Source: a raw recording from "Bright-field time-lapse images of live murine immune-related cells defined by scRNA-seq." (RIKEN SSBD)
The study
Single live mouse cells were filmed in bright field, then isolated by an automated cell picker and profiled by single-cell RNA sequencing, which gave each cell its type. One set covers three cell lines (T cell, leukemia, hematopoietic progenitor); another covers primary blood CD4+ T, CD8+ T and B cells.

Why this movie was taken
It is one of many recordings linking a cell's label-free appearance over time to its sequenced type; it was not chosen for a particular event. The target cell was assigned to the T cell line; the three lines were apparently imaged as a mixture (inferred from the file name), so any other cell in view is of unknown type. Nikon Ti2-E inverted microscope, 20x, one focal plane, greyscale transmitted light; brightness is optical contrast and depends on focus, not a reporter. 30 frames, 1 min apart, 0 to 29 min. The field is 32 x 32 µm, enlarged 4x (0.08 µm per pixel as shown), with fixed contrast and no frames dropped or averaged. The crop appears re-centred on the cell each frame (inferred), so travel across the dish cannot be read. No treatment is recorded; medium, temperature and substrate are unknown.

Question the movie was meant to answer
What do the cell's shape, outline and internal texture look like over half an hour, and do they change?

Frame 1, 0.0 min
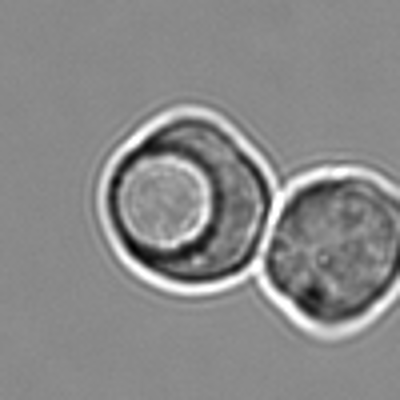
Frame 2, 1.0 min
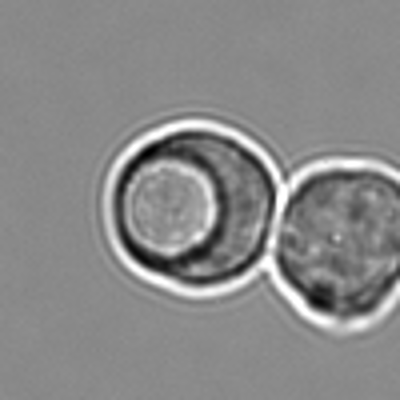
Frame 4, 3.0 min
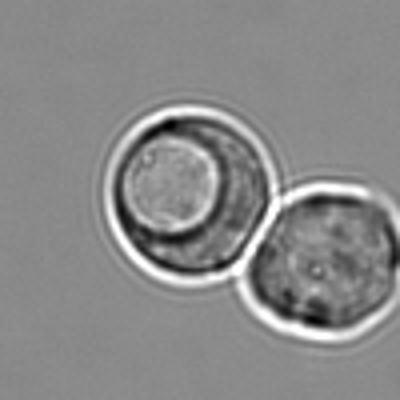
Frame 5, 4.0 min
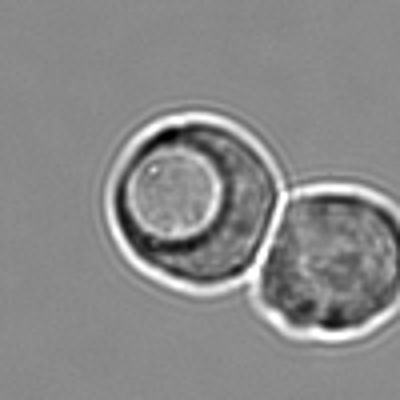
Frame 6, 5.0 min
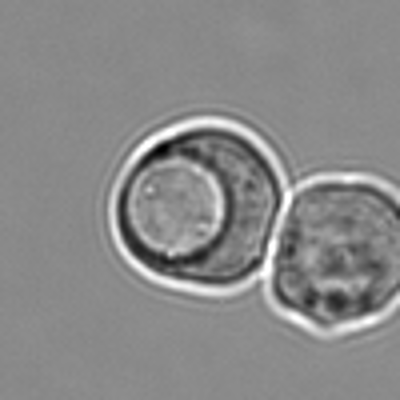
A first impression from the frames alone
One giant, smooth compartment persists for the whole recording in a lymphocyte. The frames show a single round compartment about 7 µm wide in a cell about 13 µm wide. It stays circular and within several percent of its width while the cell outline changes every minute or so. Its border is bright on the inside and the cell's edge is bright on the outside, so both are bright on the medium-like side; this supports fluid of lower refractive index than cytoplasm. Persistence for 29 min is certain and a fluid vacuole is likely; its origin is unknown. Candidates are a swollen endolysosome, fused macropinosomes, or the emptied vacuole left after another cell was engulfed and digested. One large vacuole with almost no smaller ones is less like general vacuolation, which usually gives many, but one focal plane could hide others. The background does not mention vacuoles, and the earlier comparison with three cells of the same line found no similar one.

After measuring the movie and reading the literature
One giant fluid-like vacuole persists in a T-line cell
In one of four filmed mouse T-line cells, a single round compartment almost 8 µm wide, most likely a fluid-filled vacuole of unknown origin, kept its size and shape in all 30 frames of a 29-minute film.

The tests that would settle the nature of this compartment (z-stack, membrane dye, dextran, lysosomal and pH markers, transcriptome) were not available. What follows concerns one cell.

A lymphoid cell normally has a thin rim of cytoplasm around a large nucleus. This T-line target, 1 of 4 T-line cells and 1 of 6 cells opened, instead carries one large round compartment away from its neighbour, leaving a crescent of cytoplasm.

The observation holds. An edge fit in 30 of 30 frames gives 7.76 ± 0.15 µm with axis ratio 0.976, in a cell about 14 µm wide whose own ratio ranges from 0.83 to 0.97 in the 27 frames segmented. No growth is shown. Brightness, saturation and frame differences show no splice, and enlargement of the images cannot create such a ring. One correction: it is not uniformly smooth. From frame 4, grains and later dark patches lie within its circle at changing places; one plane cannot tell whether they are inside.

A fluid filling is likely, not proven. The interior is brighter than cytoplasm and the rim polarity is opposite to the cell edge's in 30 of 30 frames. A light-propagation model with assumed indices gave these signs for fluid in 6 of 6 defocused settings and for a dense sphere in 0 of 6. Against it: at exact focus the model is indecisive; a nucleus-like sphere has the same signs and differs only in a weaker rim; the rim is weak in 7 frames, one of them within the nucleus-like range. An open pocket is not excluded.

It does not repeat in 5 of 5 other movies. Median ring score was 95 here against 40-56, although single frames overlap. One other T-line cell has a 4.2 µm round body of opposite contrast and ambiguous nature, so large round bodies are not unique to this cell. Six cells give no frequency.

The origin is untested. Swollen endolysosome or fused macropinosomes is most likely by prior knowledge; T cells take up fluid this way, though macrophage macropinosomes shrink in the same time. A vacuole left by a digested cell is possible, but no engulfment or inner cell is seen.

The record does not mention vacuoles and no source paper was found. The nearest paper opened, PMC11542918, describes giant unilocular vacuoles in detached secretory-type epithelial cells, mostly under actin inhibition. Lymphocyte vacuoles are also known. What remains new is one well-measured example in a T-line cell, a lead to check against its transcriptome.

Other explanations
1. Swollen endolysosome or fused macropinosomes (about 60%, the leading origin). For: T cells do macropinocytosis, macropinosomes 0.2-10 µm in general. Against: no fusion, and no shrinkage in 29 min, although macrophage macropinosomes shrink within about 30 min. Untested: dextran history, LAMP1, pH.
2. Emptied vacuole of an engulfed, digested cell (about 15%). For: single and giant; grains and dark patches could be remnants; entosis stages include a shrunken inner cell in an enlarged vacuole. Against: no engulfment seen and no inner-cell body in frames 1-3. Untested: donor-cell label.
3. Open invagination or dimple (about 8%). For: it abuts the cell edge. Against: near-complete round rim in 29 of 30 frames while the outline changes. Untested: dextran, z-stack.
4. Nucleus (about 7%). For: large and round; same model signs as fluid; frame 17's rim is weak enough. Against: rim too strong in most frames; no comparable ring in the other five cells, though their nuclei were not identified. Untested: DNA dye.
5. Dense inclusion or live engulfed cell (about 3%). Against: polarity and medium-like interior in 30 of 30. For: allowed by the model near exact focus.
6. Focus artefact, bubble or overlying object (about 2%). Against: stays within the cell, off-centre by a constant distance, in every frame measured.
7. Culture stress or degeneration: compatible with rival 1, not testable here. The cell keeps changing outline and was later assigned a type.

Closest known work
Nearest opened: PMC11542918 (passages), giant unilocular vacuole by a macropinocytosis-like process. Same: one giant fluid vacuole in a non-attached cell. Differs: epithelial cells of secretory origin, mostly under actin inhibitors (only occasional cells without), vacuole nearly fills the cell; other tissue types tested did not form it, and no lymphocyte line appears in the passages read. Left as new: only one untreated T-line cell with such a look, without markers.
PMC7358670 (passages): vacuolated lymphocytes in CLN3 disease; 1-3% of control lymphocytes have one to five small vacuoles. Same: vacuoles in lymphocytes. Differs: human blood smears, storage disease, no time-lapse.
PMC9630563 (passages): macropinosomes in immune cells including T cells. Differs: review; resolving rather than stable.
PMC10907354 (passages): entosis stages, crescent host nucleus, signet-ring look. Differs: mainly epithelial tumours, inner cell visible.
PMC7495748, PMC10035239 (search abstracts only): signet-ring B-cell lymphoma. Same look; different species, lineage, fixed tissue.
PMC10803372, PMC6150535 (search abstracts only): endolysosomal vacuolation after PIKfyve inhibition; drug-induced.

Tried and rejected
Second cell-outline segmentation merged the two cells in many frames and was discarded, with its area and volume fractions. A check kept except frames 3, 6, 14.
Growth of the compartment: small slope, confounded by rim contrast; rejected.
Free movement of grains in the lumen: positions change, but 1-min sampling and one plane give neither identity nor depth; the filter maximum often sits at the mask limit. Not claimed.
Ring search: bright-inside median 94.9 at 7.84 µm here, against medians 40-56 at about 2.6-3 µm in the other five. It is not a clean separation frame by frame: the lowest frame here (60.7) overlaps the highest in others (up to 72.9), and one printed frame of plate15_8 fits 8.3 µm, probably its cell edge, which has inverted focus (inference). The search does find the plate16_10 body. Dark-inside scores are partly raised by cell edges (plate13_42, median 78.4) and are not evidence by themselves.
Index of the plate16_10 body: mixed cell-edge polarity, so dense body or vacuole cannot be told.
Could processing have produced it? The 4x bicubic enlargement (native 0.32 µm) limits fine detail and sub-pixel accuracy but cannot make a 24-native-pixel ring in 30 frames; no averaging or frame dropping is recorded. Single-plane projection could make overlying grains look internal and could hide an opening. The re-centred crop hides dish travel and the start and end of the vacuole's life.

